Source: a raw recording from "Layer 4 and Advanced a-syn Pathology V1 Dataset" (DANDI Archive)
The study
Mice received alpha-synuclein preformed fibrils, which seed Lewy-like aggregates, in primary visual cortex (V1). Neuronal calcium was then imaged in vivo, in layer 4 (Scnn1a-Cre:GCaMP8s mice, 3-6 months after injection) and at an advanced stage (Thy1-jRGECO1a mice, 11-13 months).

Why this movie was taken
It is one of many recordings collected to follow activity in injected cortex, and was not chosen for what it shows. It is a spontaneous activity run from live mouse 1165, 13 months after injection; the file does not say whether fibrils or control material was injected. Two-photon imaging of jRGECO1a, a red calcium indicator in excitatory neurons, brighter when they fire; it does not label aggregates. Left: fluorescence, fixed contrast. Right: same field, rise above each pixel's 30th percentile in this clip (0 to +23%); fine speckle is noise, embossed edges are tissue motion. The clip is 59.6 s, 150 frames, 0.4 s apart, each averaging 4 raw frames (10 Hz), taken from the middle of a 3000-frame run. Frames were rigidly aligned and smoothed, so brief events are blurred; bleaching is uncorrected. Scale not recorded; orientation may be rotated or mirrored.

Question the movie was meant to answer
During spontaneous activity, does calcium signal change in this field and, if so, where, when and in how many cells?

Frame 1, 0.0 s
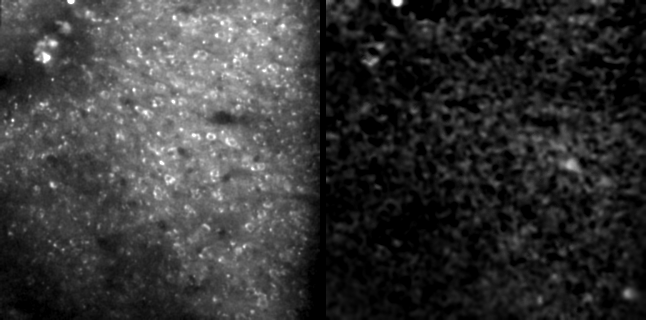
This is a sheet of mouse V1 in which excitatory neurons, mostly pyramidal cells, carry jRGECO1a. Each spike opens voltage-gated calcium channels; calcium binds the indicator, which brightens within tens of milliseconds and, in Thy1-jRGECO1a mice, fades with a half-time of about 0.1-0.2 s after visual responses (PMC6181368). Frame averaging and smoothing therefore set the apparent length of a short burst, about three frames here. Spontaneous firing reflects recurrent excitation, thalamic drive and brain state, restrained by unlabelled inhibitory neurons. The recording asks how much of that activity persists, and whether cells fire singly or together, 13 months after injection; without knowing what was injected, no change can be assigned to fibrils.

At this moment the network is mostly quiet. Many cells show as rings because the indicator fills the cytoplasm and is kept out of the nucleus, while dark gaps are probably vessels. The compact bright grains may be indicator trapped in lysosomes, known for jRGECO1a (PMC4846379), or age-related lipofuscin; resting brightness therefore does not equal firing. Against this, one soma-sized spot, about five cell widths from the largest dark gap, stands above its own baseline, with a fainter haze around it that could be active neuropil, and a second spot lies near the field's corner. These are probably single neurons firing. The bright clump in the dim region shows a patchy rise that motion could produce.

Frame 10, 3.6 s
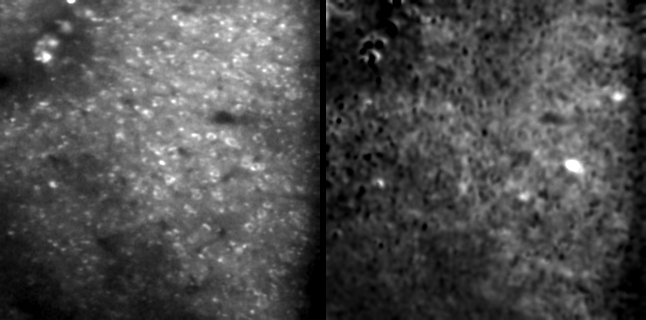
The network moves from sparse firing towards a shared active state. The main neuron, on the large vessel's side of the field, stays bright, climbs at 1.2-1.6 s with a haze around it, is lost at 2.4 s and returns at 3.2 s, then flares at 3.6 s to about 28% above its quiet level. That suggests repeated bursts, although tissue motion around 1.6-2.4 s could have exaggerated the gap between them. The corner cell fades by about 1.6 s, so the two are not locked together.

A neuron near the field's edge starts to rise with the main neuron at 3.2 s and reaches an equal 28% at 3.6 s, when two weaker soma-sized spots join, one close by and one far across the field. The neuropil, the mesh of dendrites and axons, brightens over much of the field, by about 9% near the edge cell, whereas the bright clump of trapped or autofluorescent material changes by under 2%, as expected of calcium rather than illumination. This is probably synaptic drive reaching many cells but pushing few into strong firing, perhaps with a shift in arousal or movement. This frame is smeared, which dims grains and lifts their surroundings, but the milder rise at 3.2 s came before most of the smear.

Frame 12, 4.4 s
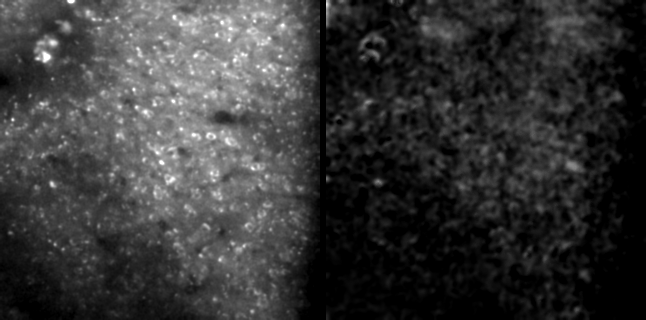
The shared active state ends within about 0.8-1.2 s, and the network falls back towards quiet. The main neuron's calcium signal drops from about 28% above its quiet level at 3.6 s to 21% at 4.0 s, 8% at 4.4 s and almost nothing by 4.8 s, so its burst has probably stopped, leaving calcium to be pumped out and buffered while the indicator unbinds. The edge cell matches it closely, at 28, 22 and 11%, so the two probably received and lost the same drive. The cell close by is nearly lost at 4.4 s, and the far cell keeps a small remnant.

Neuropil dims steadily over the same frames, as expected if common synaptic drive were withdrawn. Two diffuse patches along one margin outlast it, perhaps local dendritic or axonal activity. The tissue is smeared through 4.0 s and much sharper at 4.4 s, so movement may have lifted part of the neuropil haze and the weaker spots. It would not readily make two separate somata rise and fall by the same amount, so these two neurons are the best-supported responders.

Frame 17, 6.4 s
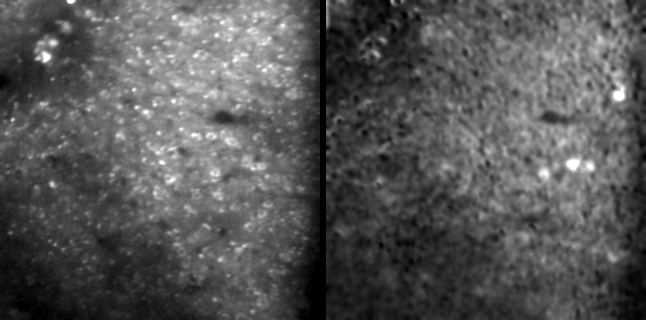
A second, stronger shared episode builds after about a second of quiet. The first cell to brighten, at 5.2-5.6 s, is a neuron farther from the vessel that then fades, so it probably fired on its own. The main neuron recovers slowly from 5.6 s and flares at 6.4 s, together with one neighbour on each side and the cell near the field's edge; the edge cell brightened in the previous episode too. Neuropil rises modestly at 6.0 s, then sharply on this side of the field and less in the dim region.

Tissue around the edge cell rises by about 11%, but the bright clump by only about 4%, arguing against a simple change in illumination or detector gain. Common excitatory drive, perhaps during arousal or movement, probably pushes a few cells past threshold while exciting many weakly. Tissue smears again from about 6.0 s, so motion may inflate the neuropil rise, but movement itself commonly accompanies V1 activation in awake mice. The return of the main and edge neurons together strengthens the reading of a shared state.

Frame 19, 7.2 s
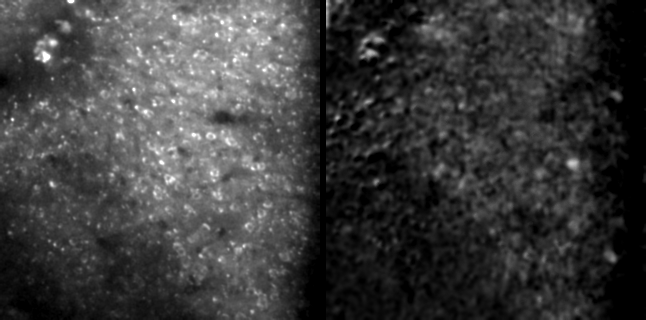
The second shared episode collapses within about 0.8-1.2 s, but its cells do not peak together. The edge neuron and the main neuron's two neighbours are strongest at 6.4 s, whereas the main neuron and another cell farther along the margin peak at 6.8 s, probably because they fired slightly later or longer. Both neighbours then fade alike, to about 5% above their quiet level by 7.2 s. The main and edge neurons still keep 11-13%, a larger remnant as expected after larger responses, and lose it by 7.6 s. The margin cell also persists at 7.2 s, when the tissue around it is already quiet, which supports later firing there.

Neuropil dims slightly, then sharply, as if shared synaptic drive were withdrawn. At 6.8 s it is still raised although the tissue already looks less smeared, which favours real activity over blur alone. The margin darkens at 7.2 s, probably because tissue or shading shifted, so the decline of cells there may be exaggerated.

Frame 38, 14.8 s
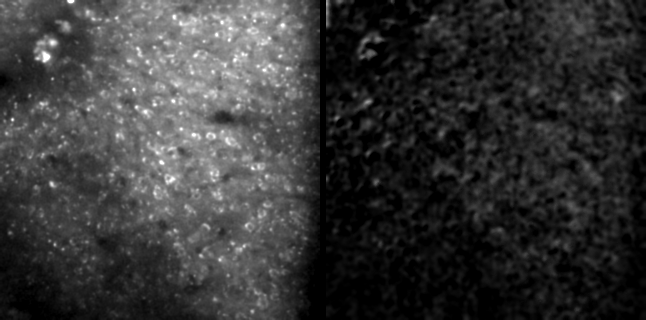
The network passes through three more active phases, near 9.6-10.0, 11.6-12.4 and 13.2-13.6 s, with partly different cells in each. First, neuropil rises across much of the field and the edge cell flares with a companion beside it; the main neuron adds only a weak signal at 10.0 s. Shared drive therefore need not recruit the same neurons equally, probably because each cell's inputs and inhibition differ.

After quiet near 10.8-11.2 s, the edge cell returns strongly at 11.6-12.0 s with a milder neuropil gain and is already fading at 12.4 s, while the margin cell that fired late in the second episode and a new cell deeper in the field reach their strongest then. The margin cell stays bright to 13.6 s, so it probably fires through this phase and the next. At 13.2-13.6 s the main neuron and both its neighbours reappear, joined by a new cell beside the vessel, while the edge cell is only moderate. Embossing accompanies this phase, so part of the haze may be motion. All fade by 14.4 s, and a faint edge-cell signal at 14.8 s is a fresh rise rather than a remnant.

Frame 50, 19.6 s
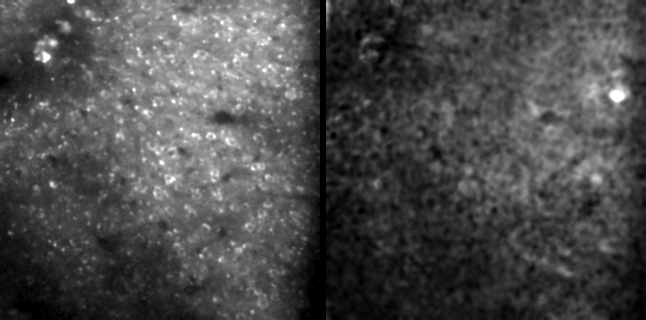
The network runs through one long active phase, falls nearly silent, and starts another, with the edge cell prominent in both. The edge cell leads, flaring at 15.2 s as neuropil begins to rise broadly, together with the main neuron's edge-side neighbour, another cell close by and the corner cell. It is at or near the display ceiling to 17.2 s, suggesting repeated or sustained firing. Others take turns: the main neuron climbs from 15.6 s, overtakes its neighbour by 16.0 s and is strongest at 16.8-17.2 s; the far cell peaks near 16.0-16.4 s; the corner cell rises in two steps to its greatest flare at 17.2 s, when a cell near the margin also peaks.

By 18.0 s mainly the corner cell's remnant is left, and at 18.4-18.8 s the field is near or below baseline, probably from lost synaptic drive plus a small focus shift.

The edge cell and neuropil begin to return together at 19.2 s and flare at 19.6 s, with a weaker cell nearby. Strong embossing marked 16.4-17.2 s, but this haze is smooth, the tissue fairly sharp, and the bright clump rises only about 2% against 12% around the edge cell. This is my best evidence so far that the neuropil swell is not just blur.

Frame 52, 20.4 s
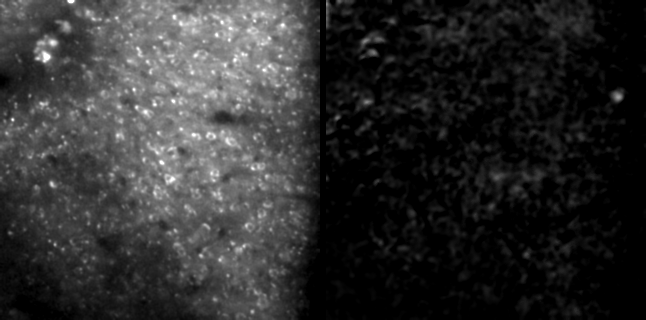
The new active phase proves brief: the network is quiet at 18.8 s, active at 19.6 s and nearly silent again by 20.4 s, whereas the edge cell's previous bout lasted about 2 s. Neuropil weakens faster: beside the edge cell it drops from about 14% to 9% above its quiet level between 19.6 and 20.0 s, while the edge cell itself only slips from 44% to 37%. By 20.4 s most neuropil is near or below baseline and the edge cell keeps about 12%. A weaker soma-sized spot on the same side fades with the neuropil and is lost.

Shared synaptic drive was probably withdrawn first. The edge cell may have fired slightly longer, or simply held more calcium to clear; blur across frames prevents separating these. The fall by 20.0 s comes while tissue is still fairly sharp, so it is probably real. At 20.4 s, embossing and a darkened margin suggest a small shift, which exaggerates the final drop there, including the edge cell's.

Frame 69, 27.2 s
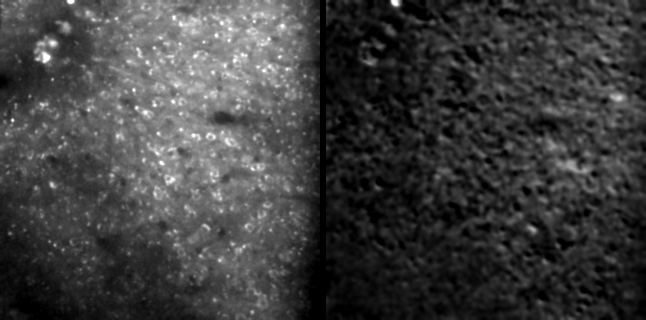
The network stays mostly quiet for several seconds after 20.4 s, then passes through two modest shared phases. The edge cell's remnant is gone by 20.8 s, in keeping with calcium clearance after its burst. A faint, diffuse signal appears at the edge cell at 22.0 s and at the main neuron from 22.4 s. At 23.2-23.6 s these two brighten together, each 15-18% above its quiet level, with a mild neuropil rise, so they probably share the drive. At 24.0 s the main neuron and neuropil fade while the edge cell stays bright longer. From 24.8 to 26.4 s neither cell stands out, but the margin darkens with tissue shift then, so weak firing there could be hidden.

At 27.2 s neuropil rises across much of the field, more on the edge side, with a moderate edge-cell signal, a diffuse patch at the main neuron's place and a small spot deeper in the field. This resembles common excitation that brings few cells to strong firing. Embossing makes the neuropil rise less certain than at 19.6 s. The isolated bright grain at the field border is probably motion rather than spiking.

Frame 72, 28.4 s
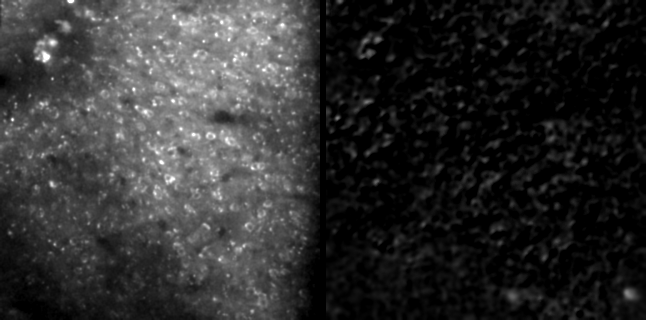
The weak shared phase ends by 28.4 s, and its last active cells lie away from those that opened it. At 27.6 s neuropil is still raised with less embossing, which makes the rise I doubted at 27.2 s somewhat more credible. The diffuse patch now concentrates into the main neuron's soma, so this cell fired too, with active neuropil or a weaker neighbour beside it.

A cell near the corner, the one active at 0.0 and 17.2 s, becomes clear at 27.6 s, peaks around 28.0 s at about 50% above its quiet level as neuropil falls sharply and the edge cell is nearly lost, and is still clear at 28.4 s. A fainter spot near the same border follows a similar course, while the main neuron leaves only a remnant at 28.0 s. Late recruitment probably reflects local inputs or delayed excitation; continued firing, as well as calcium clearance, could prolong the signal. A tissue shift probably exaggerates the neuropil and edge-cell losses, but would not readily explain two compact spots outlasting them.

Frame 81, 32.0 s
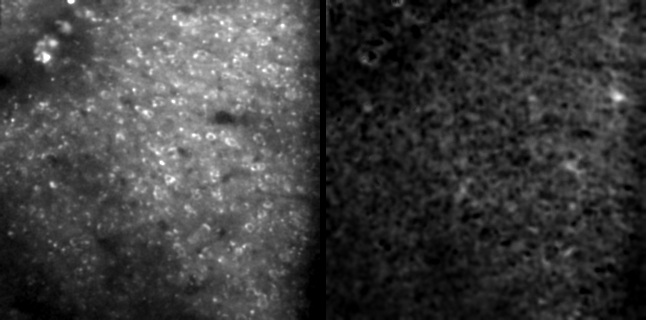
The network completes one brief shared active phase and enters another about 1.6 s later, with the main and edge neurons leading both. First the corner cell fades to a trace by 28.8 s, consistent with the end of its late firing. After a quiet spell, neuropil rises by 30.4 s, mainly on the edge side, as the edge cell flares to about 22% above its quiet level and the main neuron responds more moderately, at about 12%. Both weaken with the neuropil at 30.8 s. By 31.2 s both are essentially lost, although a tissue shift probably exaggerates that drop.

At 32.0 s the pair returns at much the same strengths, with neuropil raised more widely. Embossing is weak in both phases, so motion alone is an unlikely cause. Shared drive can recruit different cells, as seen earlier, but this repeat, after their joint responses at 3.6, 6.4, 23.2-23.6 and 27.6 s, suggests that these two neurons are reliably closer to threshold or share inputs. The corner cell does not clearly join.

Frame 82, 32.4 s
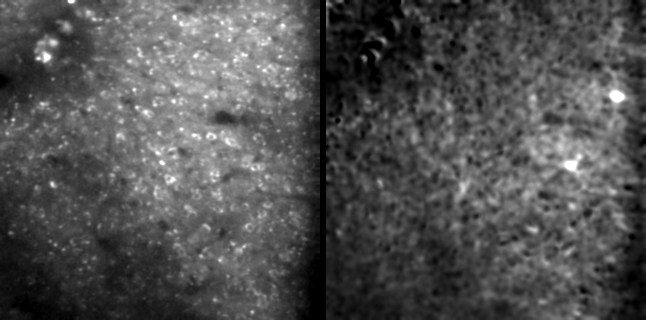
The shared active phase strengthens sharply within 0.4 s, and its two leading neurons move from moderate to strong firing together. The edge cell doubles to about 45% above its quiet level and the main neuron more than doubles to about 29%, so each has probably fired a burst, with calcium entering faster than it is cleared. The main neuron's signal is now clearly a compact soma with a small bright spot and short extensions beside it; the extras could be its proximal dendrites or a weaker neighbour.

Neuropil brightens across much of the field, most on the edge side and in a haze between the vessel and the main neuron and least in the dim region around the bright clump, as if excitatory drive were widespread but locally uneven. A few small spots, already faint at 32.0 s, rise with it, too weakly to count as firing cells. Embossing of the clump shows a tissue shift, which may inflate the haze but hardly explains two somata flaring.

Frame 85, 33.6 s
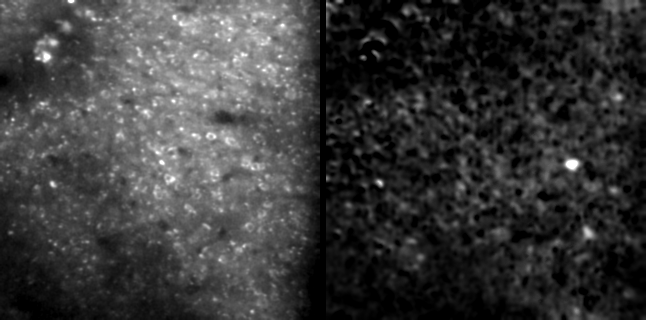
The shared active phase ends by 33.6-34.0 s, and the two neurons that flared together now separate. The edge cell is strongest at 32.4 s and falls to about 16% above its quiet level by 33.6 s, while the main neuron keeps climbing, from 29% at 32.4 s to 40% at 33.2 s, and still holds 36% at 33.6 s. The main neuron therefore probably goes on firing after the edge cell has stopped. Its side spot and extensions fade by 33.2 s, as expected if thin dendrites clear calcium faster than the soma, though a weaker neighbour could do the same.

A third cell, farther from the vessel, becomes clear at 32.8 s, peaks at 33.2 s at about 32% as neuropil dims, and is fading by 33.6 s, another case of late recruitment. Neuropil, including the haze beside the vessel, loses its rise steadily from 32.8 s, probably as synaptic drive is withdrawn. Uneven darkening suggests a tissue shift exaggerates the last drop. The far cell across the field also strengthens, but it sits on a very bright compact body, so firing there is less certain.

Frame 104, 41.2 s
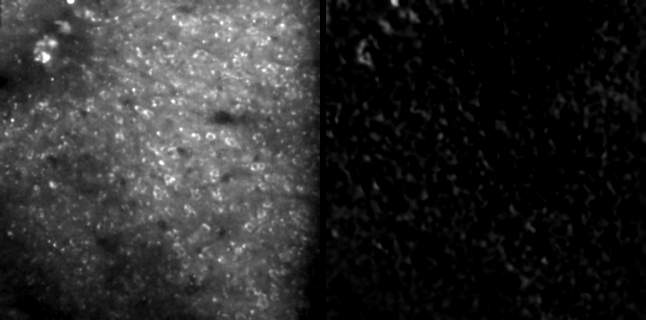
The network falls quiet for several seconds, then the main and edge neurons lead another shared active phase. The main neuron's strong signal shrinks to a faint trace by 34.8 s and is gone by 35.6 s, as expected once firing stops and calcium is cleared; the late third cell is already lost at 34.4 s. A weak diffuse rise at 36.4-37.2 s carries only a hint at the main neuron.

By 38.8 s the edge cell flares, the main neuron rises more moderately, and neuropil brightens mainly on their side. The phase grows from there: at 39.2-39.6 s neuropil spreads over most of the field, the edge cell reaches about 44% above its quiet level and the main neuron about 27%. Shared drive is probably strongest on their side, although embossing and shading near the margin may inflate the early haze. At 40.0 s the edge cell is still bright, with a lobe that could be a dendrite or its earlier companion, while the main neuron and neuropil weaken. All are lost by 40.8 s, probably through withdrawn drive, exaggerated by a tissue shift. The pair is therefore often co-recruited, but the ratio of their responses varies.

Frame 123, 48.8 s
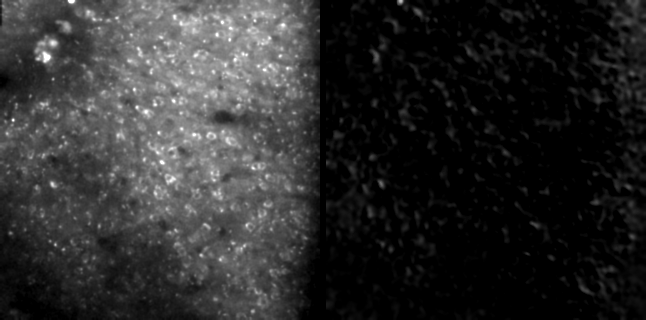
The network shows two faint events and one clear shared active phase in an otherwise quiet stretch. At 41.6-42.0 s one soma-sized cell deeper in the field brightens weakly, as the edge cell gives a faint signal. At 43.2 s neuropil rises mildly with another faint edge-cell signal, and both fall away by 44.0 s, so this is a separate small phase rather than a steady build-up.

By 44.8 s neuropil is raised again over much of the field, most toward the margin, and at 45.2 s two neurons stand out: the edge cell, about 38% above its quiet level, and the main neuron's edge-side neighbour, about 30%, its strongest response so far. The main neuron beside it responds only weakly. Similar shared drive has thus shifted from the main neuron to its neighbour, probably through differences in local input or inhibition. Coarse embossing then probably inflates the haze but would not favour one of two adjacent somata.

Both somatic signals fade at 45.6 s and are gone by 46.0-46.4 s, consistent with firing having stopped and calcium being cleared. The faint marginal brightening at 47.6-48.8 s is streaky, without a compact soma, so it is probably mostly tissue shift.

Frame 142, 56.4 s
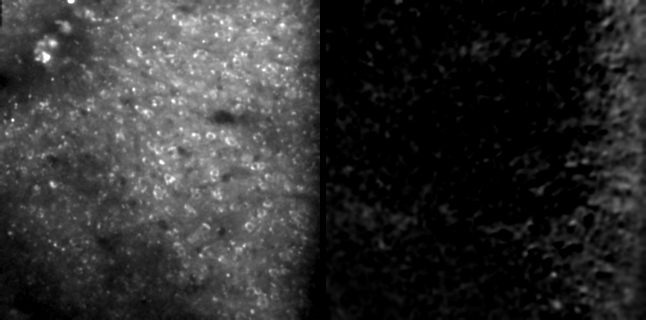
The network passes through two more brief shared active phases, the second weaker, and the edge cell is the only neuron that clearly stands out. From near silence at 48.8 s, neuropil rises smoothly across most of the field by 49.6 s and the edge cell flares to about 35% above its quiet level, holding near that at 50.0 s. Embossing is slight away from the bright clump, so this swell is probably real synaptic drive. Both signals are gone by 51.2 s, consistent with drive withdrawn and calcium cleared.

At 52.4-52.8 s neuropil rises again, more grainily, and the edge cell rises with it to only about 18%, probably from fewer spikes, then fades by 53.6 s. The main neuron does not clearly join either phase, so similar drive recruits the earlier partner unreliably.

Quiet follows at 54.0-55.2 s. Slow dimming of the field, by about 4% over the recording so far, makes these later phases look weaker than they are. The marginal band at 56.4 s is streaky and lacks a clear soma at the edge cell, so it is probably mostly a tissue or shading shift, although weak neuropil activity beneath it cannot be excluded.

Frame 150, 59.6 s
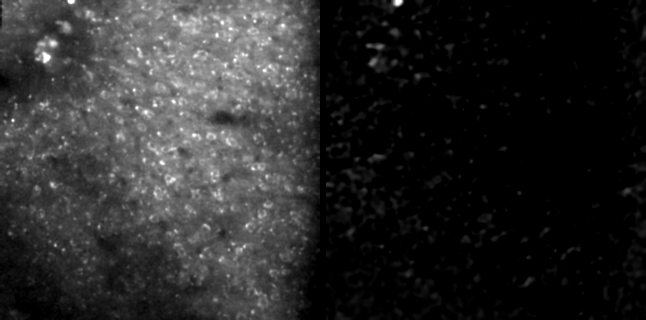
The network ends the clip with one weak active phase and then near silence. From 57.2 s a single compact, soma-sized signal stands out on the edge side of the main neuron, amid a grainy rise across much of the neuropil. It lies exactly where the main neuron's edge-side neighbour flared at 6.4 and 45.2 s, so it is probably that cell. It peaks at 57.6 s at about 24% above its quiet level, is dimmer at 58.0 s and gone by 58.4 s. Rise and fall look equally fast, as frame averaging would make any short burst look. The edge and main neurons stay quiet, so this cell can fire without its usual partners.

The tissue is smeared at 57.2 s about as much as at 3.6 and 6.4 s, yet the field brightens by only about 3%, so smear alone does not produce the larger neuropil swells of those episodes. The marginal band persists through 57.6 s and is largely lost by 58.4 s, still without a clear edge-cell soma, so it remains probably mostly tissue shift. The clump and border grain brighten as most of the field falls below baseline, which fits movement or focus change better than firing; bleaching may deepen the apparent silence.

Overall, this field shows brief recurring phases, each with few strongly responding cells and variable partners.

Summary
Excitatory V1 neurons brighten when spikes admit calcium that binds jRGECO1a, then dim as firing stops and calcium is cleared. The clip shows a mostly quiet network interrupted by about a dozen clear shared phases and several fainter ones, including 3.6, 6.4, 9.6-10.0, 15.2-17.6, 19.6, 27.2, 32.0-33.2, 39.2-39.6, 45.2 and 49.6 s. In most of them neuropil rises by about 4-9% across the field together with one to five strongly responding somata, at roughly 15-45% (the corner cell reached about 100%), and both usually fade within one to two seconds. Shared synaptic drive, restrained by inhibition, is the probable cause.

The main neuron and the edge cell recur together at 3.6, 6.4, 16.0-17.2, 23.2-23.6, 27.2-27.6, 30.4, 32.0-33.2 and 38.8-40.0 s, yet the edge cell also responds with little or no main-neuron signal (11.6-12.0, 19.6, 49.6 s) and the main neuron without it (0.0 s). After about 40 s the main neuron's strong responses stop and its edge-side neighbour takes the larger share at 45.2 and 57.6 s, while the edge cell still reaches 35-38%. The apparent late silence is partly a slow 4% dimming of the field against a fixed baseline.

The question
Largely answered for this minute. Calcium signal does change, both in single somata and in neuropil. Two neurons recur most clearly, the main neuron (0.0, 7.2, 33.6 s) and the edge cell (19.6, 32.4, 49.6 s), followed by the main neuron's edge-side neighbour (6.4, 15.6, 45.2, 57.6 s) and the corner cell (0.0, 17.2, 28.0 s). Counting briefer, weaker responders gives about 17 candidate cells, mostly on the vessel and edge side, where neuropil also rises most. Gain or illumination change is an unlikely cause, because the bright clump rises only about 1-4% while tissue around the edge cell rises about 7-13%. The smooth neuropil rises at 19.6 and 49.6-50.0 s are most convincing; embossed ones, such as 27.2 s, are less so. Exact counts and durations are limited by motion and by smoothing, which spreads a short burst over about three frames. Nothing here can be attributed to fibrils, because the injection is unknown and there is no comparison.

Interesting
1. The main neuron and edge cell repeatedly flare together, but with unequal strength, and adjacent neurons can swap places, as the main neuron and its neighbour do at 45.2 s. They may share inputs or sit closer to threshold than others. Fairly sure of the recurrence, unsure of the cause. Test: correlate motion-corrected, neuropil-subtracted traces over all 3000 frames against time-shuffled data.

2. Some neurons peak late or outlast the neuropil, such as the corner cell at 28.0-28.4 s, a third cell at 33.2 s, and the main neuron, which peaks at 33.2 s, 0.8 s after the edge cell. Indicator decay is fast in Thy1-jRGECO1a lines (half-time about 0.1-0.2 s, PMC6181368), so continued or delayed firing is likelier than slow clearance alone. Moderate confidence. Test: compare onset times in raw 10 Hz data, then use faster imaging or targeted electrical recording.

3. Shared phases tend to coincide with blurring of the tissue, though not with sideways drift. Arousal or locomotion may drive both, or focus shifts may add to the neuropil signal. Blur alone is not enough: at 57.2 s it is as strong as at 3.6 and 6.4 s, yet the field rises less than half as much. Moderately sure of the association, not of its cause. Test: record running, pupil and breathing alongside a calcium-insensitive fluorophore.

